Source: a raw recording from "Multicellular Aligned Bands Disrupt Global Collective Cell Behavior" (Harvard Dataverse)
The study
The authors confine primary pig aortic valve interstitial cells to collagen circles, nominally 400 µm across, microcontact-printed on polyacrylamide gels of about 20 kPa, and study their collective behaviour. Cell type is inferred from the paper; files are unlabelled.

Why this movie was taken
It is one of a series of untreated islands imaged about daily on culture days 1 to 4, in standard medium (DMEM, 10% FBS). Other experiments used time-lapse or calcium depletion. Grey is 10x phase contrast, about 1 µm per pixel (inferred); there is no fluorescent marker. Four frames: 0, 27.4, 50.8 and 80.1 h; frame 1 is about 24 h after seeding. Per the paper, medium was changed every 48 h and a caspase dye (not shown) was added before imaging. The island was relocated and cropped each day, so position, focus and contrast vary; black margins lie outside the camera field. Background was evened out, with one fixed contrast. Single cells cannot be followed between frames.

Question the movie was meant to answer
What, if anything, changes in the number, shape and arrangement of cells on a confined circular island over four days, and where?

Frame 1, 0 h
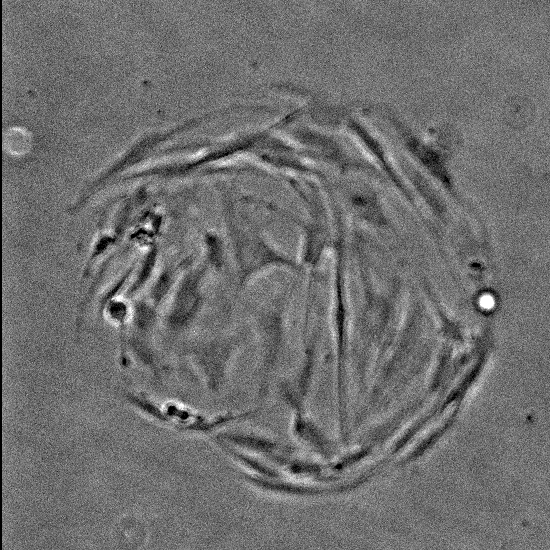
Valve interstitial cells are the fibroblast-like cells that maintain the aortic leaflet's matrix. They grip collagen through integrins and pull on it with actomyosin; in other cultures, stiffer hydrogels push pig valve cells toward a contractile myofibroblast state (PMC9472021). Here the gel resists their pull, and the cells adhere mainly where collagen was printed, so each cell is balanced by the substrate and, through any cell-cell contacts, by its neighbours. Cells at the border have no neighbour on one side. The series asks whether division, loss and mutual alignment change this population over four days.

About a day after seeding, the cells have already spread over most of the circle, leaving the surrounding gel essentially bare, but the layer still stops short on the left and lower-left flank, where its outline is indented. Rim cells are slender and lie along the boundary, most clearly at the upper and lower-right arcs, probably because they elongate along an edge with little to grip beyond it; other fibroblasts on round patterns also line up this way (PMC8478414). Inside, probably broad, flat cells give faint contrast and agree only weakly in direction: a long, thin cell or cell border spans much of the interior, while shorter cells on the left flank lie oblique to it. A few rounded, refractile bodies sit near the rim; they could be dividing, dying or poorly attached cells, and phase contrast alone cannot say which.

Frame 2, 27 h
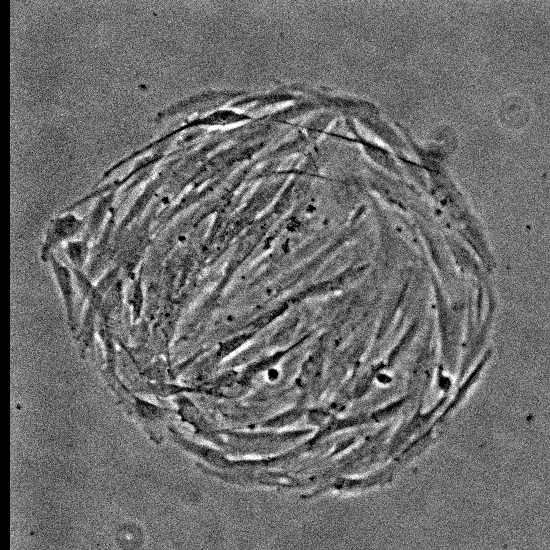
The valve cells have crowded and begun to order collectively. Many more slender, close-packed cell profiles now fill the island, so division since day 1 probably outpaced loss, although sharper focus also makes thin cells easier to see. The broad, flat cells of the interior have largely given way to spindles sharing an oblique axis, while cells along most of the border still follow its curve. In other crowded spindle-shaped cells, steric packing and contractile coupling align neighbours; here the confining edge probably imposes a second direction, and the two meet where interior bands abut the rim at the lower left and upper right.

The layer has also taken up the space it left on day 1: on the left and lower-left flank its border now lies about 20 to 45 µm farther out, ending in a corner-like point. The cells may have covered collagen left empty earlier, or bridged past an imperfect boundary. The earlier refractile rim bodies are gone or changed, with compact, haloed ones now in the lower interior and near the lower-right rim; the scattered dark granules could be debris or vesicles, and neither establishes death.

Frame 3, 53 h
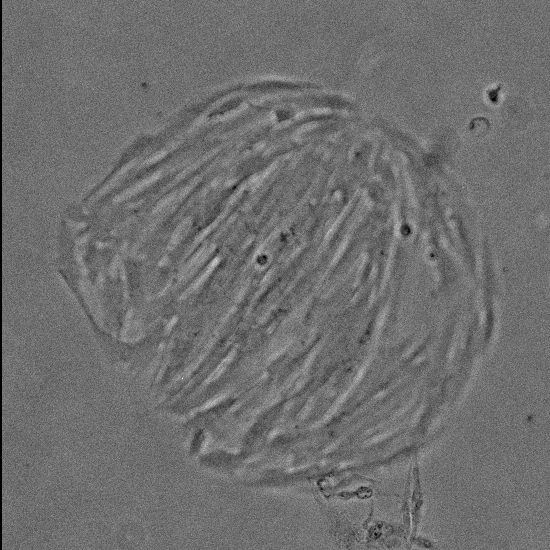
By about 51 h (the recorded time for this frame), the valve cells have consolidated their order around one axis, which has turned by roughly 10° since 27 h. Spindles now run from the lower-left border toward the upper right, where they curve and converge, and oblique cells meeting the border end-on have replaced the lower-left band that had followed the edge. Cells along the top, right and bottom still track the boundary, so mutual alignment probably now outweighs edge guidance mainly at the ends of the axis.

At the lower left the layer has pulled inward by roughly 10 to 35 µm, giving up much of the ground it gained by 27 h, and the left corner has receded slightly and blunted. Where the cells converge at the upper right, the rim is broken by a small step. Aligned actomyosin pulling end-on could strip weakly held border cells, though cell loss or failing collagen attachment would look similar, and a very thin margin could be lost in the softer focus.

Below the island, a slender cell-like body meets the rim near granular, rounded material. It may be an escaping or newly attached cell, so the printed edge may not stop every cell. Softer focus prevents judging cell number.

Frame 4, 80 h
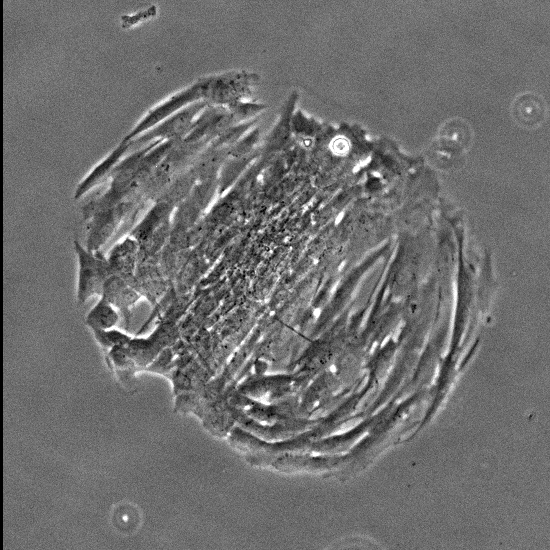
By day 4 the valve cells keep their shared oblique axis, but the layer is now failing at both ends of it. At the upper right the whole border has drawn in by roughly 20 to 40 µm, replacing a rounded rim with a flattened, ragged edge bounded by a notch at the top, where the rim was continuous at 51 h. At the lower left, gaps have opened inside the flank and the rim is scooped into concave arcs between remaining attachment points, although just to their left a thin strand of cells again reaches out to about the 27 h border, so this flank does not simply keep retreating. Such arcs suggest contractile cells pulling on fewer anchors; cell death or failing collagen attachment could also open gaps, and in other valve-cell cultures contraction of the layer and apoptosis are linked (PMC10778193).

Along the axis, the middle has become a dense, granular band of narrow streaks, perhaps layered cells with matrix or vesicles; the fine texture is stronger there than on the flanks, so sharper focus alone does not explain it. Cells at the lower right still curve with the boundary in clear arcs, and edge-following cells can again be seen along the bottom left.

Refractile round bodies sit near the ragged upper-right end, and the slender body below the island has gone, so no lasting outgrowth formed. Phase contrast cannot settle whether cells died or whether their number fell.

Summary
Valve interstitial cells grip printed collagen and pull on it with actomyosin, so each cell balances its substrate, its neighbours and, at the rim, an edge with no neighbour beyond it. At 0 h, about a day after seeding, slender cells lined much of the border around probably broad, flat interior cells that agreed only weakly in direction, and the left and lower-left flank was not yet filled. By 27 h crowded spindles filled the island, probably through division, the empty flank was covered, and the interior shared an oblique axis while most rim cells kept to the curve. By about 51 h this axis had tightened and turned by roughly 10°, running from the lower-left border to a convergence at the upper right, and the lower-left border had pulled inward by roughly 10 to 35 µm. By 80 h the axis persisted with a dense, granular middle, the upper-right border had drawn in by roughly 20 to 40 µm with a notch at the top, and gaps and concave arcs had opened at the lower left. Crowding, alignment and then loss of edge integrity is the visible sequence. Contractile pulling could link these steps, but cell death or failing collagen attachment could also explain the last one.

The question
The movie answers this partly. Arrangement changes clearly: a weakly ordered interior at 0 h becomes an oblique array by 27 h, strengthened at about 51 h and kept at 80 h. Edge-following cells persist mainly at the upper left, right, bottom and lower right. Shape changes from broad to spindle-like in the interior between 0 and 27 h. Integrity falls at the lower left from about 51 h and at the upper right by 80 h, with only a small break there at 51 h. Number is not settled. Cell profiles appear to increase from 0 to 27 h, but without a nuclear marker, and with changing focus, later gain or loss cannot be counted. Three other untreated islands of the series also crowd and align around one axis, each in its own direction, so the ordering is not peculiar to this island. Daily views still cannot show causes.

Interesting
1. Border loss is concentrated near the ends of the alignment axis, while edges with parallel cells stay mostly intact. Two of three other islands also show an inset or notch near one end of their own axis by day 4; the third shows no clear excess there. End-on cells may load their anchors more, or collagen may be weaker at some places: the lower-left flank that was lost here was also the last to be filled. The pattern is visible, the cause is a guess. Test with orientation and traction maps across many islands, labelled collagen and myosin inhibition.

2. The granular central band at 80 h could be layered cells, deposited matrix, vesicles or dying material. Two of three other islands also have a finer-textured middle than flanks on day 4, so it is probably more than focus, but confidence in its identity is low. Test with confocal stacks of nuclei and collagen, a death marker and a mineral stain.

3. Oblique cells on the left flank at 0 h already lie close to the later axis, but the interior as a whole was about 35 to 40° away from it. In the other islands the day-1 interior was within about 10° of the final axis in two and over 40° away in one, so early alignment does not reliably predict the collective direction. Chance seeding, gel or print asymmetry could each set it. Test with hourly time-lapse, comparing early and final axes across islands.

